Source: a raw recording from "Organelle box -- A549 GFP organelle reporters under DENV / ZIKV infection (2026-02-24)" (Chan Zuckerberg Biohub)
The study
Live A549 human lung adenocarcinoma cells, each well carrying one GFP-tagged organelle marker, were imaged in 3D on a spinning-disk confocal, uninfected or infected with Dengue or Zika virus. With this marker there are 17 uninfected fields (wells A2, B2), 9 Dengue (C2) and 9 Zika (D2).

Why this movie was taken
It is one uninfected control field (well A2), a comparison for the infected wells. Left panel: GFP-tagged TOMM70, marking the mitochondrial outer membrane, as a maximum projection that may not span the cells' whole depth. Right panel: label-free phase of the same field, one plane. Both are grey. Scale 0.352 µm per pixel. There are only 4 frames, at 0, 6, 12 and 18 h after the first frame, so cells can move, divide or detach unseen between frames. GFP is reduced in size and shown with gamma 0.7 and fixed contrast; the brightest parts can saturate. No correction for bleaching, drift or focus was added. No channel reports infection, and the machine-predicted nucleus and membrane channels are not shown. Fields of one well may overlap and are not independent replicates. Nobody chose this recording for what it shows.

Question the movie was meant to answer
Without virus, what do the mitochondria and the cells look like over 18 h, and does anything change?

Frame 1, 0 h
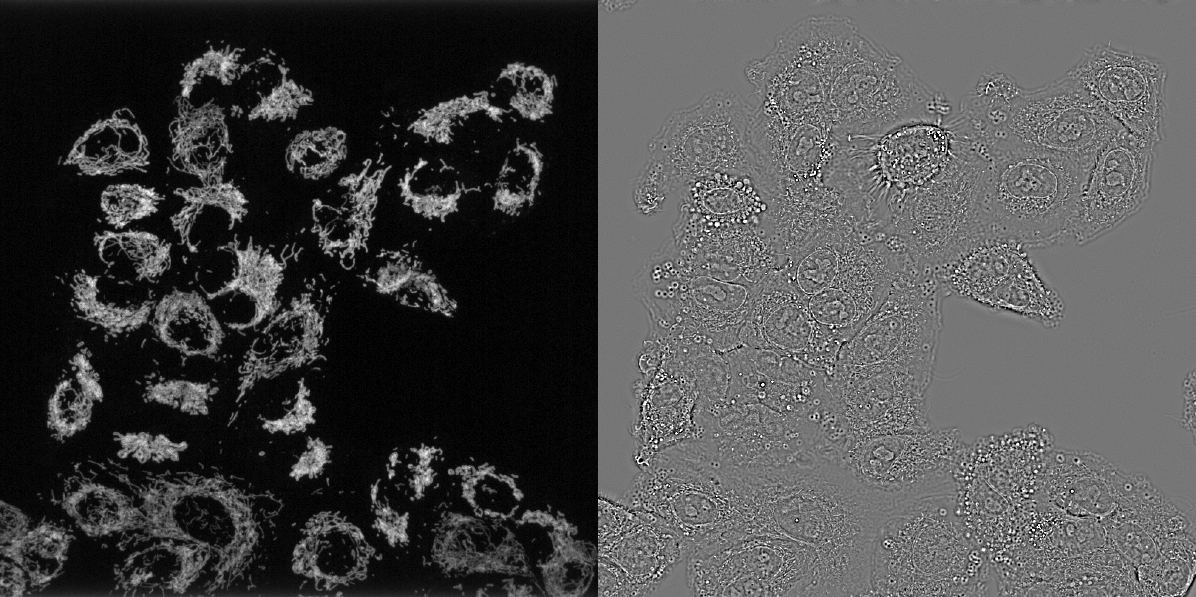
These are A549 cells, a lung epithelial cancer line that spreads and divides as cohesive sheets, and TOMM70-GFP outlines their mitochondria. TOMM70 is an outer-membrane receptor that accepts chaperone-bound precursor proteins for import, and in other work it also links MAVS to antiviral signalling (PMC7583919). Mitochondrial shape normally reflects a balance of fusion by mitofusins and OPA1, fission by DRP1, and transport along microtubules. Dengue and Zika have been reported to disturb that balance (PMC4696832, PMC7785723), so this uninfected field shows how much change arises without virus.

At the start the cells form a subconfluent sheet, with about a third of the surface still free. Most keep tubular mitochondria crowded around the nucleus, often massed on one side, with short separate pieces toward the thin periphery. Fusion therefore seems to prevail over wholesale fragmentation, although fine connections are lost where tubules overlap. A tapered outline at the free edge already holds two nuclei, so it is two cells pressed together or one binucleate cell, with crowded, overlapping networks. Cells near the bottom look dimmer, but TOMM70-GFP falls off there in other fields too, so this need not be lower expression. One compact cell stands on retraction fibres with mitochondria ringing its centre; it has probably pulled in its edges, either before mitosis or while losing adhesion. Several cells carry clustered round vesicles or droplets, whose identity phase cannot settle.

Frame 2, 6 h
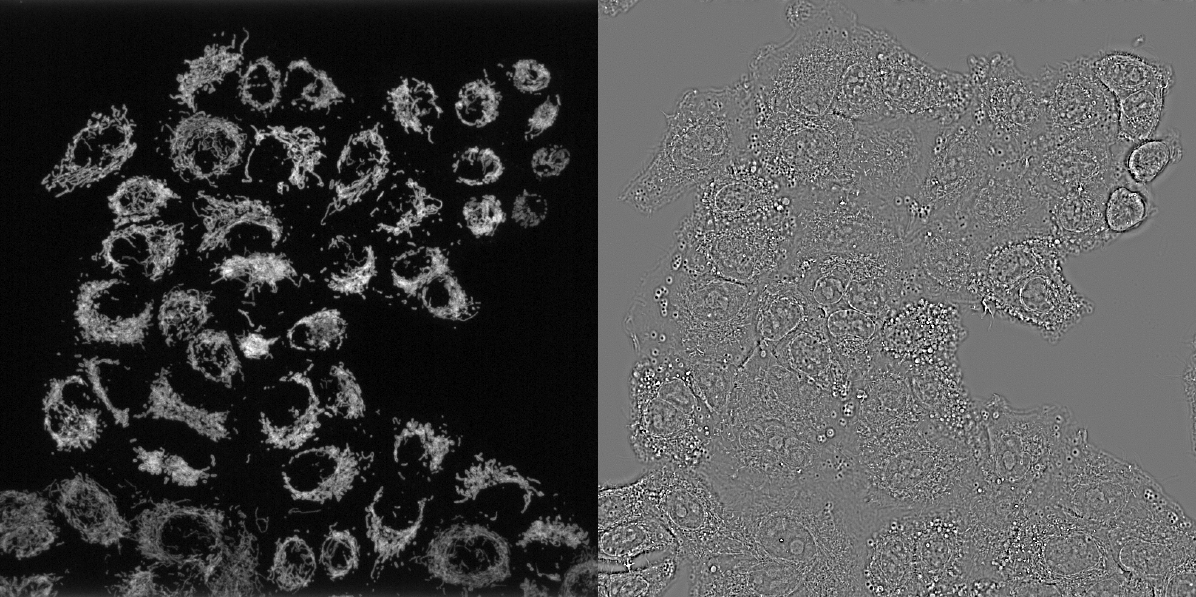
Over these six hours the uninfected cells have proliferated strongly. Mitochondrial networks rise from about 35 to about 49, counted by eye, though some cells may have moved in from outside. The clearest case is the limb of the sheet toward the upper right: four large flat cells stood there, and now there are eight smaller ones. Their mitochondria together cover about the same area as before (roughly 870 then, 980 µm² now), so each holds about half a former network. Division with shared inheritance of mitochondria explains this best. Two of the eight are small, rounded and side by side at the free edge, probably daughters that have not respread; their dimmer TOMM70-GFP could come from mitochondria outside the projected depth.

The tapered outline at the free edge held two nuclei at the start and still does; these now lie further apart, each ringed by its own mitochondria, so the pair has spread rather than shown a new division. The compact cell on retraction fibres is gone, and flat cells with tubular networks occupy its surroundings. Division and respreading fits best, though detachment cannot be excluded. Cells have also largely filled the notch along the upper edge.

Mitochondria remain mostly tubular and perinuclear. In other work DRP1 fragments them at mitosis and fusion rebuilds them as cells exit (PMC8595210), so tubules in presumed daughters are consistent with rebuilding already done.

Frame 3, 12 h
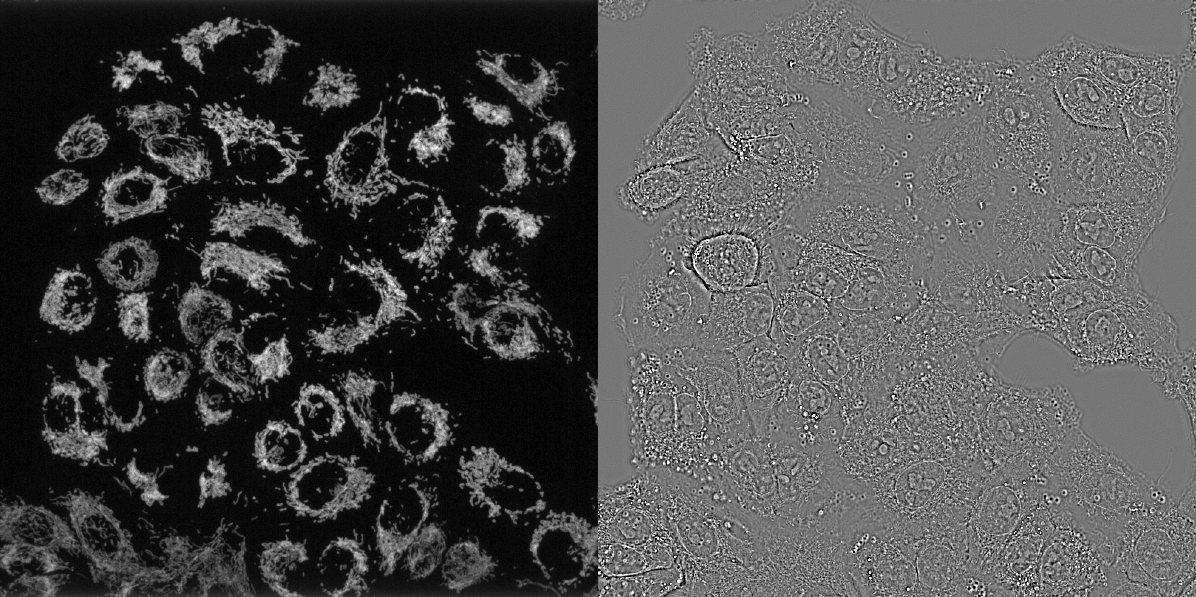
The uninfected sheet is still closing its open space, and its right-hand cells have now met neighbours that reach in from beyond the field. The bay has thereby become an enclosed hole of about 1,500 µm², and free surface has dropped from about a quarter of the field to about a sixth. Two cells, probably the pair from the tapered outline, now sit on the hole's upper border, about 25 µm further out, which suggests lamellipodial crawling together with growth in cell number. The two small rounded cells at the free edge are gone, and flat neighbours with brighter TOMM70-GFP occupy that area. This fits daughters respreading and bringing their mitochondria into the projected depth, though six hours is too long to trace them with certainty.

Division probably continues at the left. One flat cell with a long network has been replaced by two compact cells side by side, each with a network about a third as large, and a nearby ring-shaped network has given way to two. A newly rounded cell stands inside the left part of the sheet, its dimmer mitochondria ringing the centre, possibly approaching mitosis.

Most networks remain perinuclear and tubular, and tubule length across the field has not measurably changed. Single cells differ: a vesicle-rich cell near the top has almost only short mitochondria, so local fission may be outpacing fusion there, through cell-cycle state or mild stress. Short mitochondria in an individual cell are therefore not by themselves a sign of infection.

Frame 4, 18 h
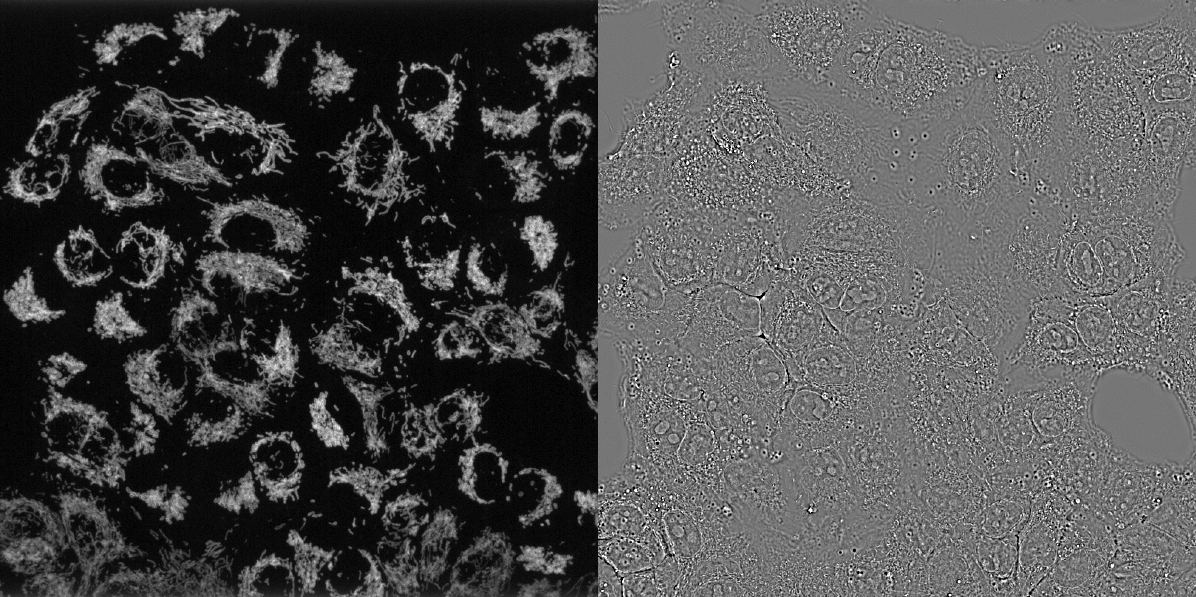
The uninfected sheet is nearly confluent, with free surface down to about 8% of the field. The rounded cell inside its left part has probably completed mitosis: two flat cells now lie side by side there, with mitochondria curving around each nucleus in roughly mirror-image arcs. These arcs contain long, thin tubules, so each presumed daughter inherited a share of the mitochondria, and fusion has probably rebuilt or preserved them. Their summed TOMM70-GFP is about twice that of the rounded cell, more probably because spreading brings mitochondria into the projected depth than because the organelles doubled. Six hours separate the frames, so the division itself was unseen.

The hole that was already enclosed has shrunk by about half, to roughly 750 µm², as cells advanced chiefly from its left side. Crawling, spreading and added cells could all contribute.

Mitochondrial shape still differs between neighbours. One cell near the upper left now carries conspicuously long, parallel tubules where it probably had shorter, thicker pieces six hours earlier, so a network can apparently re-elongate within one interval. The mitochondria near the top remain short. Across the field, however, neither average tubule length nor the spread between cells has grown. Local differences in fusion and fission, perhaps linked to cell cycle or crowding, could explain this. With most networks still perinuclear, the control shows growth and variation rather than field-wide mitochondrial collapse.

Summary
These uninfected A549 cells crawl, spread and divide as an epithelial sheet. TOMM70-GFP marks the outer membrane of mitochondria, whose shape reflects fusion, fission and transport along microtubules. At 0 h the sheet was subconfluent, most cells held tubular networks around or beside the nucleus, one compact cell stood on retraction fibres, and a tapered outline at the free edge already held two nuclei. By 6 h the compact cell was gone, and four large cells in the upper-right limb had given way to eight smaller ones with about the same total mitochondrial area. At 12 h the sheet had met neighbours from beyond the field, turning the right-hand bay into an enclosed hole; more presumed sister pairs had appeared at the left, and one cell had rounded up. At 18 h two flat cells occupied the rounded cell's place, and the hole had shrunk by about half. The simplest reading is proliferation, with daughters inheriting mitochondria and rebuilding or keeping tubules, while migration closes space. No division was seen directly. Mitochondrial shape varied between neighbours throughout, but most networks stayed perinuclear.

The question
Partly answered. Without virus, mitochondria are mostly tubular and perinuclear at all four times, with short rods in some cells from the start. What clearly changes is the sheet: free surface falls from about a third to about 8% of the field, and networks counted by eye rise from about 35 to about 60. Three other uninfected fields fill in too. Individual cells differ in network shape, but neither average tubule length nor the spread between cells changes consistently, and there is no field-wide fragmentation, collapse or evident cell loss. Six-hour gaps hide divisions and possible detachments, and tubules crowded in a projection can only be measured roughly. TOMM70-GFP also looks dimmer toward the bottom edge, here and on average in the other fields examined, including infected ones; uneven illumination or projection depth is the likely main cause, so brightness should not be compared between cells without correction. One field cannot show the normal range or a virus effect; that needs the other uninfected, Dengue and Zika fields, compared at similar density.

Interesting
1. The presumed daughters at 18 h carry mitochondria in roughly mirror-image arcs. Sisters may inherit matching organelle and microtubule layouts; in other human cells Miro and Cenp-F carry mitochondria toward the daughters' periphery at the end of mitosis (PMC4538849). The symmetry is fairly clear, the kinship probable. Imaging every few minutes with a tubulin marker would test this.

2. The vesicle-rich cell near the top at 12 h has mostly short mitochondria, and they are still short at 18 h. Lipid loading or stress might favour fission, but the vesicle-rich tapered pair at 0 h did not have short mitochondria, so the association is weak. A lipid-droplet dye, a lysosome dye and DRP1 inhibition could separate the causes.

3. Four neighbouring cells in the upper-right limb apparently became eight within one six-hour interval. They may be recent relatives whose cell cycles are still in step, or chance and migration may contribute. The doubling is fairly clear, the synchrony a guess. A cell-cycle reporter with frequent imaging and lineage tracking would decide.

